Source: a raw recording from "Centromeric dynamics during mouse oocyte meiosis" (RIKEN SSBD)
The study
A collection of confocal time-lapses of mouse oocytes in meiosis, made to follow SUMO, PIAS ligases, Sgo2 and PP2A at centromeres, and centromeric cohesion.

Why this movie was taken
It is one of several recordings of oocytes expressing tagged SUMO1 or SUMO2 in the conjugatable (gg) form; this one is SUMO1, going by the folder name. It was not selected for what it shows and may be uneventful. No drug or other treatment is stated. Left panel: fluorescence, a maximum projection of 10 planes 2.7 µm apart; green is tagged SUMO1 ("NG" in the file name may mean mNeonGreen), magenta is not named but is probably H2B-mCherry (chromosomes). Right panel: transmitted light, middle plane only. Field 30 µm, 0.085 µm per pixel. 60 frames about 10 min apart, 0 to 591.2 min; 32 are missing and black. The meiotic stage at the start is not recorded. Whole-field jumps are probably the microscope re-centring on chromosomes. Images are smoothed, gamma 0.8, with fixed contrast per channel; bleaching is uncorrected, a weak channel may show mostly background, and projection hides depth.
Question the movie was meant to answer (inferred from the record): where is tagged SUMO1 relative to the chromosomes, and does its distribution change over time?

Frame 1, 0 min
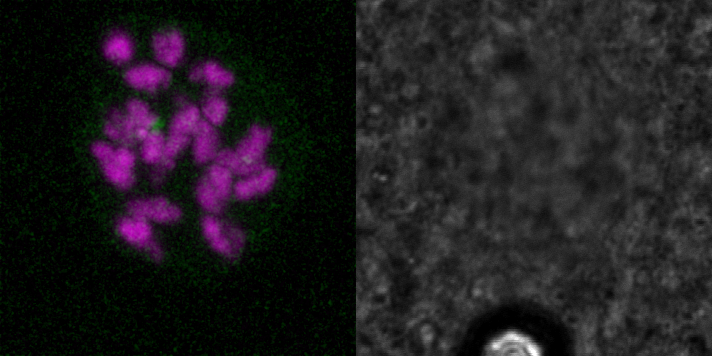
A mouse oocyte in meiosis I must separate 20 bivalents, pairs of homologous chromosomes joined by crossovers and by cohesin along their arms. Spindle microtubules pull on the kinetochores, and when separase cuts arm cohesin the homologues part, while Sgo2 and PP2A protect centromeric cohesin so that sister chromatids stay together until meiosis II. SUMO is a small protein that E1, Ubc9 and ligases such as PIAS attach to lysines through its C-terminal di-glycine, and SENP proteases remove it. The tagged SUMO1 carries that di-glycine, so its signal mixes free and conjugated protein, and the movie asks where it gathers around the chromosomes.

The oocyte is probably at nuclear envelope breakdown, with its old nucleus still recognisable. SUMO1 fills a sharply bounded, rounded compartment about 20 by 22 µm, roughly four times brighter than the cytoplasm, and every chromosome lies inside it, so the nuclear boundary still holds protein back even though transmitted light shows no clear rim or nucleolus. The chromatin, probably marked by H2B-mCherry, is already condensed into short, thick bodies consistent with bivalents, without a plate. SUMO1 is about one and a half times stronger on chromatin than in the nucleoplasm, with one distinct focus beside a central cluster and a weaker spot on another. The focus could be a centromeric site, a nucleolar remnant or a SUMO-rich body; without a centromere marker, and in projection, I cannot tell which.

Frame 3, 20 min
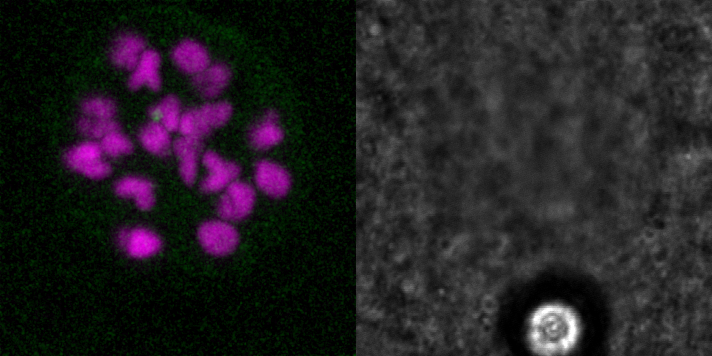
The nucleus is giving up its SUMO1 as the bivalents separate and compact, so nuclear envelope breakdown is probably under way. Nucleoplasmic SUMO1 was about four times the cytoplasmic level at 0 min and is now about two and a half times, because the surrounding cytoplasm has brightened; protein leaking through a failing envelope would do this. A thin, incomplete SUMO1 rim still marks a boundary about 23 µm across, outside all the chromosomes, perhaps membrane with pore proteins such as SUMO1-modified RanGAP1.

The central and lateral clusters have loosened into mostly distinct, smooth-edged bodies, several bent or V-shaped as expected of homologues still joined by chiasmata, and the group has widened from about 15 to 18 µm without forming a plate. Condensin-driven compaction and outward transport on a growing microtubule ball probably contribute; microtubules are unlabelled, so this remains inference.

SUMO1 has also left the chromatin, which is now no brighter than the space around it. That suits loss of conjugates, or release of bound protein, as chromosomes condense. One focus, about 1 µm across, now overlaps a central chromosome, and the weaker spot is gone. One focus among some 20 bivalents argues against general centromeric enrichment detectable at this contrast.

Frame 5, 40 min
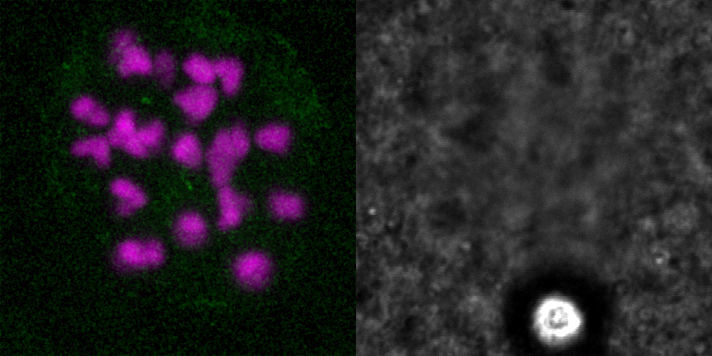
The bivalents are still spreading and changing neighbours, as expected in early prometaphase I before stable biorientation. The group now spans about 20 by 22 µm, with wider gaps and no plate, and the central crowd has opened. Microtubule-driven transport from a growing spindle ball probably moves them, although sampling is too sparse to follow each bivalent.

SUMO1 now shows a small focus lying clear of chromatin, and a short, faint streak in the central gap. If the focus is the one seen earlier, it was never firmly centromeric, which favours a separate SUMO-rich body; the streak could be SUMO1 on spindle or microtubule-organising material, but that is a guess.

The old nuclear boundary is breaking up. The SUMO1 rim that was nearly smooth at 20 min is now thickened, patchy arcs outside the chromosomes, and the cytoplasm has brightened further, so the contrast between inside and outside has fallen to about twofold. The arcs are probably envelope remnants; in other cells SUMO1-modified RanGAP1 sits at nuclear pores and at pore complexes in cytoplasmic membrane stacks, the annulate lamellae (PMC4671610). Breakdown therefore seems to run across the first 40 min. The chromosomes themselves remain without visible SUMO1 enrichment.

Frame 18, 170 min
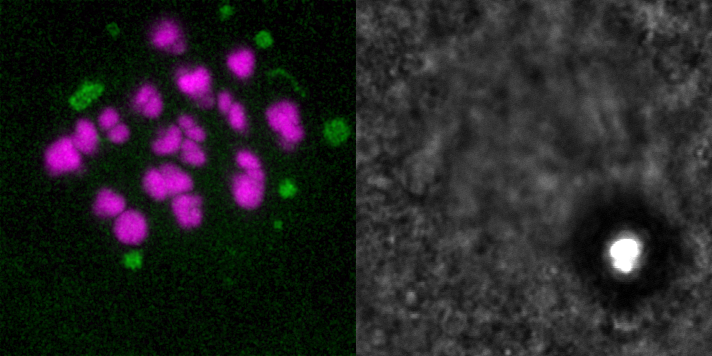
SUMO1 has gathered into discrete bodies around the chromosome group rather than on the bivalents. At least seven, about 0.7 to 3 µm across, now lie mostly at its edge, where broken envelope arcs were visible at 40 min. They are brighter despite possible bleaching, so local accumulation is likely, though the 130 min gap hides how they formed. Inside this ring of bodies SUMO1 also forms a diffuse cloud, about twice as strong around the bivalents as 12 µm away, where transmitted light shows a smoother, organelle-poor region. That is probably the forming spindle, either binding SUMO1 or simply excluding organelles; SUMO1 has been placed on the spindle in other meiotic cells (PMC4616058).

Two origins of the bodies seem plausible. Acentriolar microtubule-organising centres could be collecting SUMO1. Alternatively, the largest body's granular texture and the one thin arc suggest folded membrane or nuclear-pore material, perhaps carrying SUMO1-modified RanGAP1. A microtubule or pore marker would decide.

The bivalents have resolved into compact, often two-lobed bodies, consistent with homologues under opposing tension but still linked. They still span about 21 by 18 µm with no edge-on plate, so the oocyte is probably in prometaphase I, although a plate viewed along the spindle axis could look similarly spread. No homologue segregation or centromeric SUMO1 is evident.

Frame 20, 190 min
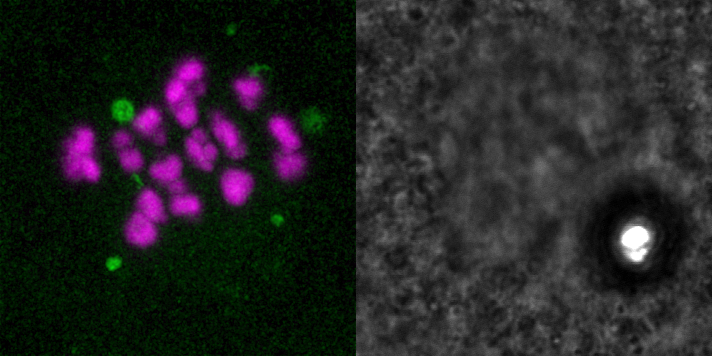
The bivalents are drawing together and taking up a shared orientation, probably as spindle forces begin to biorient them. The group has narrowed from about 19 to 16 µm on one axis while still spanning some 21 µm on the other, and several two-lobed or elongated bivalents now lie roughly parallel along the narrowing direction. That would suit homologues pulled toward opposite poles across a forming equator, but no tight plate exists, and rotation of the group in projection could contribute. No homologues have visibly separated.

SUMO1 remains in bodies around the group, about five plus an arc. The large granular one is now a round, mottled body about 2 µm wide beside a bivalent. If it is the same body, it may have rounded up or turned; the texture still suits folded pore-bearing membrane or a porous assembly. A thin SUMO1 streak, about 1 µm long, lies between two bivalents and may be a membrane fragment or a spindle-fibre segment. It is too isolated to indicate general centromeric loading, and the chromosomes otherwise show no enrichment.

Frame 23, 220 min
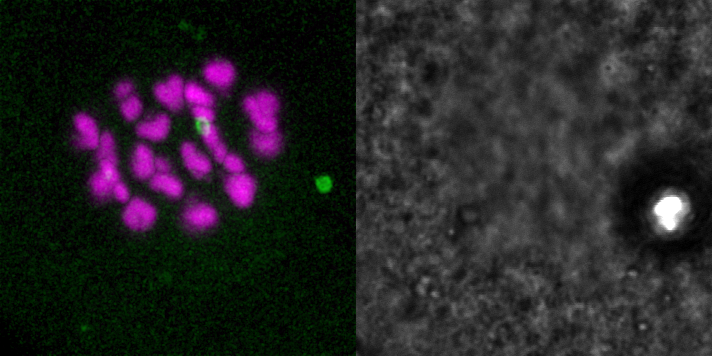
The bivalents are drawing closer together, consistent with continuing congression in prometaphase I. The group has shrunk from about 21 by 16 µm to 18 by 15 µm, and many elongated or two-lobed bivalents still share an oblique orientation, suggesting pull toward opposite poles. One chromatin strand narrows to about 1 µm; it may be a bivalent stretched across its chiasma, or neighbours overlapping in projection. There is still no tight plate or separation of homologues.

SUMO1 has been redistributed among fewer visible bodies. The large mottled body is no longer beside its bivalent; a compact body lies several micrometres outside the group, and a hollow ring just over 1 µm wide overlaps the narrow strand. With such widely spaced planes, a ring could be a single slice through a SUMO1-coated shell, which suits membrane or a porous assembly at least as well as a solid aggregate. One ring and one faint spot on chromatin do not show centromeric recruitment, and movement out of the sampled planes could explain the losses.

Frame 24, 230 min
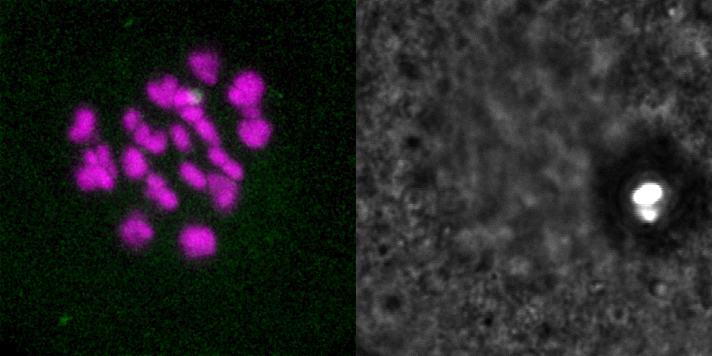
Individual bivalents are still moving independently, so alignment is not yet stable and the oocyte probably remains in prometaphase I. Several outer bivalents have moved 1–2 µm away from the centre, and the group has widened again from about 15 to 18 µm on one axis. The compaction I read as congression at 220 min was therefore at least partly temporary, or a rotation seen in projection. Most central bivalents keep their shared oblique orientation, which fits continued opposing pull on homologues. The thin strand now looks more like two two-lobed bivalents lying end to end, favouring overlapping neighbours over one bivalent stretched at its chiasma.

The SUMO1 ring, now fainter, has shifted along that chain to the side of an upper bivalent. This argues against a fixed chromosomal site and favours a separate mobile structure, assuming it is the same ring. The compact outer body is no longer visible, perhaps lost from the sampled volume or dispersed, and only weak distant streaks remain. No general centromeric enrichment is evident.

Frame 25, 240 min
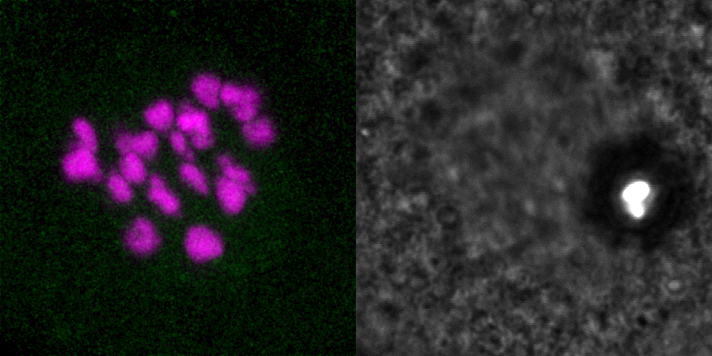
The bivalents are still exchanging neighbours, which suits a prometaphase I oocyte whose kinetochore attachments are being made and corrected. The central chain has come apart: its upper part now sits in a compact cluster, its lower part lies against lateral bivalents, and a gap of about 1.5 µm separates them. This strengthens the view that they were neighbours end to end, since homologues parting at a chiasma would be unlikely to stand alone at this stage. Several central bivalents keep their shared oblique axis, probably under opposing pull, but the group still spans roughly 18 by 16 µm without a plate.

No distinct SUMO1 body remains; even the ring beside the upper bivalent has gone. What persists is the diffuse cloud around the bivalents, still about twice as strong there as in the granular cytoplasm 12 µm away, so SUMO1 has lost its bodies but not its preference for the spindle region. Bleaching alone would hardly erase the ring in 10 min while the cloud stays constant, so it probably dispersed, was deconjugated or left the sampled planes. Its loss without a new signal on chromatin gives no sign of SUMO1 transfer to centromeres.

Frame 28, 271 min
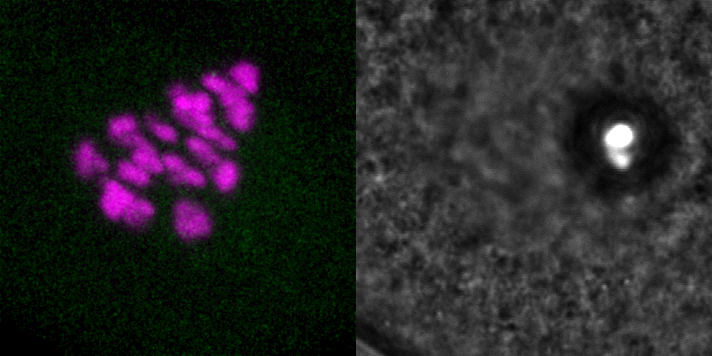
The bivalents have become much better oriented, so the oocyte is probably in late prometaphase I, with a spindle axis emerging. Most are now elongated or two-lobed and parallel, and the group has narrowed from about 16 to 12 µm along that shared axis while staying about 17 µm across it. Kinetochores of homologues pulled toward opposite poles, with chiasmata and arm cohesion resisting, would produce this. Unlike the narrowing at 220 min, it comes with broader alignment, which supports real congression, although a turn of the group in projection could contribute. The band remains loose, one rounded bivalent lies outside it, and no homologues have clearly separated.

SUMO1 has formed no new distinct bodies, so their absence at 240 min was not a one-frame dropout. A barely detectable speck at the tip of one elongated bivalent could be centromeric, since mouse centromeres lie near chromosome ends, but it is close to noise. Orientation is therefore improving without detectable general SUMO1 enrichment at centromeres.

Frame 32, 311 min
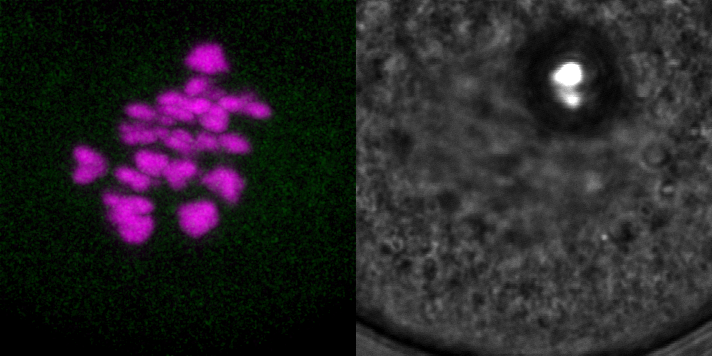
The bivalents are keeping their shared orientation without settling into a plate, so the oocyte is probably still in late prometaphase I. The common axis of the central bivalents has turned by roughly 30° while they stayed parallel, and a refractile body in the cytoplasm has swung round the group in the same sense. Rotation of the spindle or the whole oocyte therefore explains this better than independent reorientation.

Bivalents are also being rearranged within the turning array. Its upper members have packed together, while several peripheral, rounder ones remain outside, perhaps not yet bioriented or simply seen end-on. The group spans about 16 µm along the shared axis and 18 µm across it, including these outliers, so the 12 µm narrowing at 271 min was not stable congression. The end-to-end rows are probably neighbouring bivalents, since no coordinated parting of homologues is visible.

SUMO1 keeps its diffuse cloud over the bivalents, nearly twice the level 12 µm away and filling the same organelle-poor region, so it still marks the probable spindle. The cloud does not trace the chromosomes, and the speck at one chromosome tip did not persist, so it gives no support for lasting centromeric enrichment.

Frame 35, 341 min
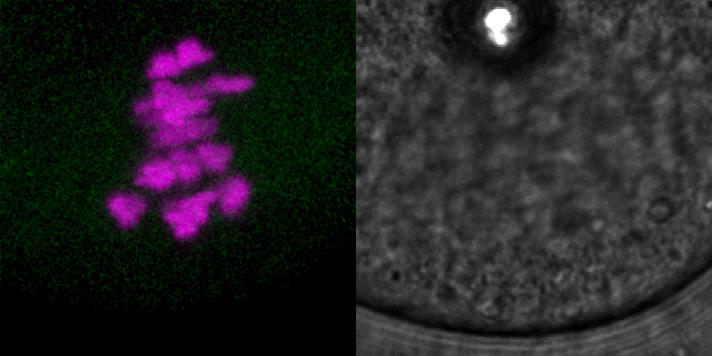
The bivalents are being drawn toward a common equator, so the oocyte is probably in late prometaphase I approaching metaphase I. Along their shared axis the central rows have shortened from about 11 to 7–8 µm, and the whole group has narrowed to about 12 µm at its narrowest, while it still spans about 17 µm across. That is what balanced pull on chiasma-linked homologues would give, although overlap in projection may exaggerate it, and the 271 min narrowing did not last.

The axis has turned by roughly 30°, and the refractile body, perhaps an injection oil droplet, has swung the same way but also moved outward. Spindle turning alone therefore does not explain everything. Rounder bivalents at both ends remain poorly aligned. The gaps lie between neighbouring rows, not across the spindle equator, so they do not indicate anaphase.

SUMO1 now forms a band stretched along the bivalents' axis, extending well beyond the chromosomes on both sides, as a spindle seen from the side would. The tagged protein may bind spindle components or may just fill the organelle-free space there, and the nearby cortex sharpens the band on one flank. There is no visible focus on chromosomes, so better alignment still brings no detectable centromeric enrichment.

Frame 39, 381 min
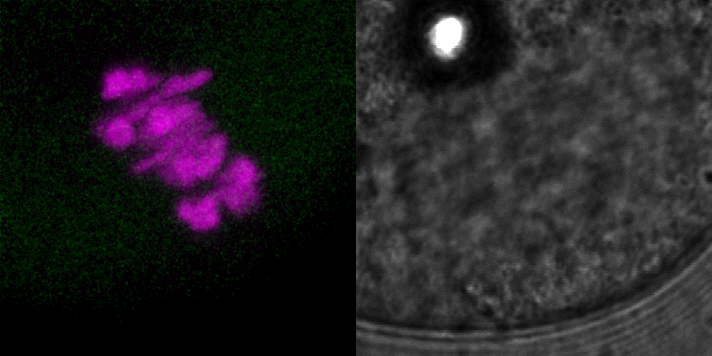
The bivalents are packing into a more continuous belt across the spindle equator, so the oocyte is probably nearing metaphase I. The detached bivalent on one side has lost its separate position, either drawn in or hidden by overlap, and the gaps among the central rows have largely closed. The group has narrowed modestly along the inferred spindle axis, from about 12–13 to 11 µm. This fits continuing congression, but one rounded bivalent still projects from the belt and two clusters remain at its end, so the plate is not tight.

The belt has turned by about 30° and the long bivalents by less. The refractile body moved in the same sense, so whole-oocyte rotation probably contributes, with some rearrangement of the bivalents. The inferred spindle axis lies roughly parallel to the nearest visible cortex, giving no sign yet of a pole approaching that cortex. No homologues have separated.

SUMO1 flanks the belt on both sides along the spindle axis, slightly stronger there than over the belt itself, and falls off toward the cortex. This is a weak spindle-shaped distribution, now only about a third above the cytoplasm, and it leaves the chromosomes without detectable centromeric enrichment.

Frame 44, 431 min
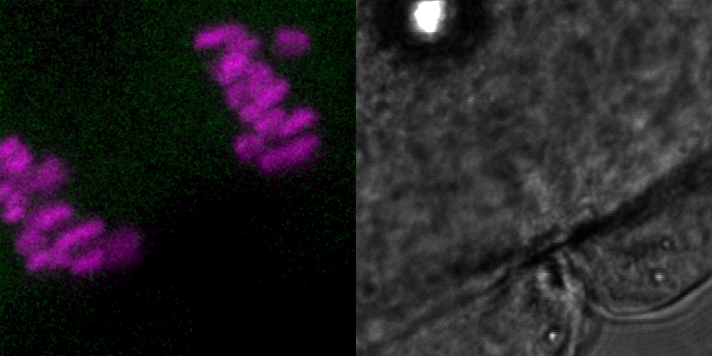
The oocyte has entered anaphase I. At 401 min the bivalents still formed one belt; by 431 min two chromosome groups lie about 20 µm apart, so homologues parted within at most 30 min. Separase, released as APC/C destroys securin and cyclin B1, has probably cut arm cohesin and freed the chiasmata, while Sgo2–PP2A should spare centromeric cohesin. The groups separated along the bivalents' shared axis, confirming it as the spindle axis. Short paired rods in each group suit sister pairs with arms trailing along it. No chromatin bridges the midzone, although one dim body trails slightly and part of one group is outside the field.

The nearby cortex has changed from a smooth arc to an oblique boundary with two pale lobes meeting at a cleft, roughly level with the midzone, and the edge of the SUMO1 haze bows inward between the two groups. This may be furrowing with cortical blebbing, but no polar body can be identified.

SUMO1 haze has parted with the chromosomes: it is strongest around each group and about a third weaker in the midzone between them. It lies around the chromosomes rather than on them, where any excess is slight, and no midzone focus is visible.

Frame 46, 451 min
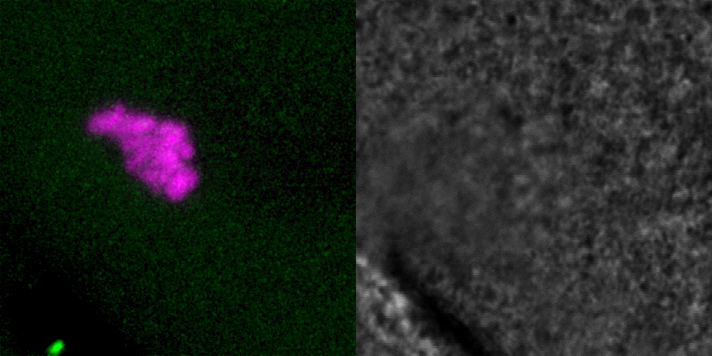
The oocyte is probably finishing anaphase I or entering telophase I. The one chromosome group in view has condensed from separate rods about 15 µm across into a clumped, slightly curved mass about 11 µm long and 6 µm wide. Chromosomes probably crowd together as poleward pull collects them and spindle tension falls, though a turn in projection could add to the overlap. Its partner is out of field, so I cannot tell which set this is or whether a polar body has formed.

An organelle-poor zone lies between this mass and the cortex, perhaps remaining spindle or midzone that excludes granules. SUMO1 is strongest in that zone, which suits soluble protein filling space that granules leave free.

SUMO1 haze around the chromosomes has risen by about half since 431 min, and the densest chromatin is only slightly brighter than the haze beside it. One bright focus, about 1 µm, lies some 18 µm away, apparently beyond the cortex. It could belong to a polar body or midbody, or be extracellular debris newly in view. The pale lobes at 431 min lacked the SUMO1 haze, so they may have been zona or other extracellular material rather than cortical blebs.

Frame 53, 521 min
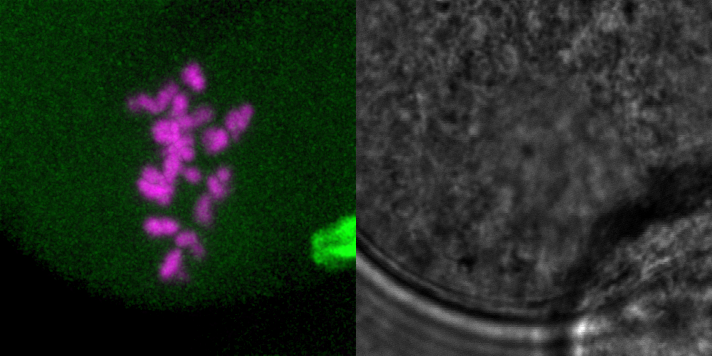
The retained chromosomes briefly take up SUMO1 as the oocyte leaves meiosis I. While they stayed clumped, from 461 to about 491 min, SUMO1 rose on the densest chromatin, to about 1.8 times its surroundings at 471 min; it faded as the mass loosened at 501 min and is nearly gone now. Metaphase chromosomes just as bright showed none, so bleed-through does not explain it. Proteins may be conjugated, or pore and envelope components may start to bind chromatin, as CDK1 activity dips between the divisions. The signal covers part of the mass and cannot be assigned to centromeres.

The oocyte is now probably in prometaphase II. Its chromosomes spread over about 18 by 10 µm as short, partly two-lobed bodies, probably dyads, sister chromatids still joined by protected centromeric cohesin. No interphase-like nucleus is visible, as expected when rising cyclin B–CDK1 drives meiosis II directly.

A granular lobe indents the cortex, probably the first polar body, although its chromosomes are out of view. SUMO1 forms an irregular patch there, a thin sheet at 461 min and now brighter and at least 4 µm across; it may be accumulating on polar-body membrane or midzone remnants, or entering the sampled planes. Within the oocyte, SUMO1 haze has about doubled since 451 min.

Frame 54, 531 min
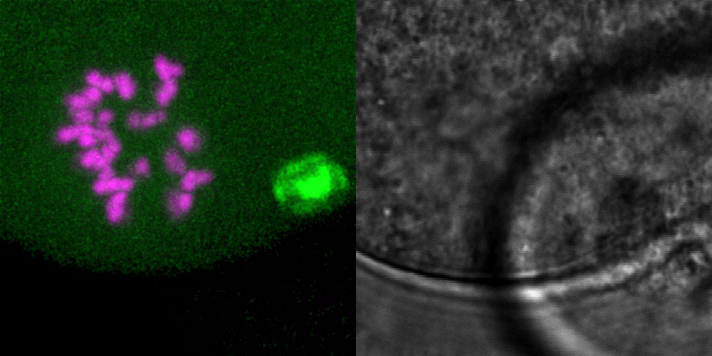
The oocyte's probable dyads are rearranging in what looks like prometaphase II. Instead of an elongated, crowded column, they now form a horseshoe around a clearer centre, about 13 by 14 µm rather than 18 by 10 µm. A growing spindle could be carrying them around its surface, as in other oocytes before biorientation, although a turn of the group could look similar. No plate has formed. SUMO1 haze now forms a rounded cloud over the group, about a third stronger than the deep cytoplasm 10 µm away, as would fit a new spindle region that binds SUMO1 or excludes organelles.

SUMO1's bright structure, now wholly in view, is a rounded body about 6 by 4 µm with a dense core and granular rim, overlapping the polar-body lobe. That makes my 521 min idea of SUMO1 spread along polar-body membrane less likely. A midbody remnant seen end-on, or pore-bearing membrane around dense material, would fit better. It shows no chromatin signal, so a polar-body nucleus is doubtful. Its position relative to the dyads is largely unchanged, so the field shift explains the fuller view. Other oocytes of this experiment carry a similar bright body near the polar-body border, so chance debris is unlikely. The dyads themselves show no detectable SUMO1 enrichment.

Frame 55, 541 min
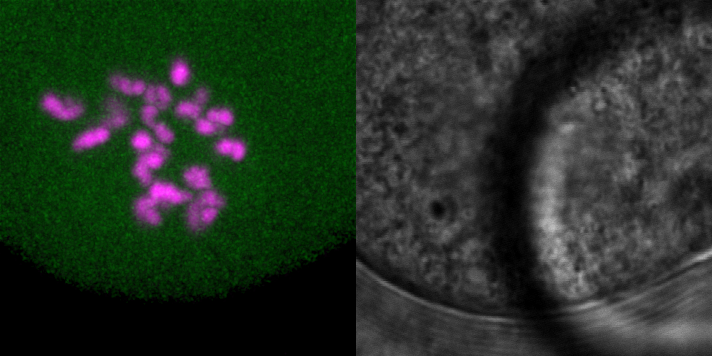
The probable dyads are scattering and resolving into individuals, so the oocyte is probably still in prometaphase II. The horseshoe has opened into a looser group about 17 by 14 µm, with two elongated bodies now well outside it. Roughly twenty short bodies can be made out, many two-lobed, which fits one haploid set of sister pairs still joined by centromeric cohesin. Their axes point in all directions, so most are probably not yet bioriented. A turn of the group may contribute.

SUMO1's large body has disappeared, although the field shift alone should have left most of it in view. The transmitted-light focus also changed, so it probably left the sampled planes; dissolution in 10 min is less likely. No SUMO1 has appeared on the dyads.

My polar-body identification now looks doubtful: the dark border continues beyond the oocyte's edge, and the SUMO1 haze crosses it unbroken, suggesting an out-of-focus object or edge, though projection could hide a cleft.

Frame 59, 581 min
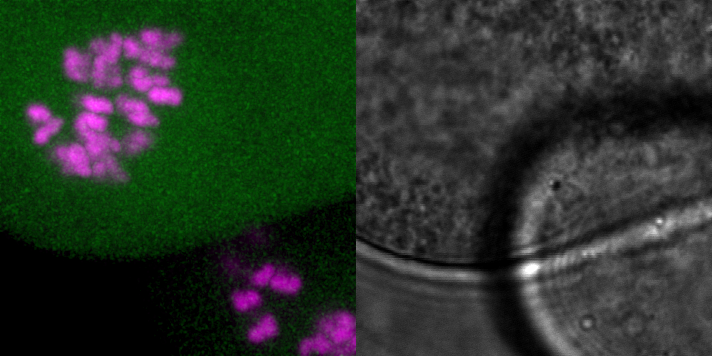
The oocyte's probable dyads are being gathered and partly aligned, which suits continuing congression in prometaphase II. The group has tightened from about 17 by 14 to 13 by 13 µm, and several two-lobed bodies now lie roughly parallel, as expected when sister kinetochores are pulled toward opposite poles and centromeric cohesin resists. A side pair remains apart and no plate has formed; rotation may contribute.

A second chromosome set lies about 20 µm away, in a compartment with a faint SUMO1 haze. It is pressed against the oocyte with only a thin border between them and no visible zona-width gap, so it is probably the first polar body, newly brought into view. Its chromosomes remain condensed, some as separate two-lobed bodies. The dark arc runs across both cells, so the lobe I called a polar body at 521 min was probably an out-of-focus object.

SUMO1 haze in the oocyte has kept rising since 541 min, by about a fifth, and is about a quarter stronger around the dyads than in deep cytoplasm 12 µm away, without marking the dyads themselves. It is only about a third as strong in the polar body, perhaps from lower content or depth, and the chromosomes there show no enrichment either.

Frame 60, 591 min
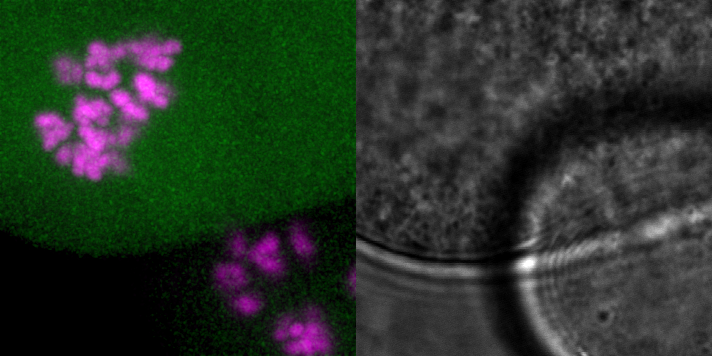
The oocyte's probable dyads remain in prometaphase II when the recording ends. The group has hardly tightened, from about 13 to 12 µm across, but the outlying side pair has closed up and moved to within about 1 µm of its neighbours, as would fit capture toward the equator. Another dyad at the opposite side stays dim and apart, so no plate has formed and sister chromatids show no sign of separating.

The polar body's chromosomes also remain condensed, and several more are now distinct near the oocyte border, spread over at least 11 µm. They may be moving on residual microtubules, but particles in transmitted light have changed focus too, so a depth shift probably accounts for part of this. Either way, they have not formed a compact nucleus.

SUMO1 stays diffuse, more than three times stronger in the oocyte than in the polar body and still highest around the dyads. Across the sampled frames its discrete bodies were transient, its only clear chromatin signal after nuclear breakdown was the brief one while the chromosomes were clumped at 461–501 min, and no lasting general enrichment at centromeres was detectable; weak centromeric conjugation could still be hidden beneath the haze.

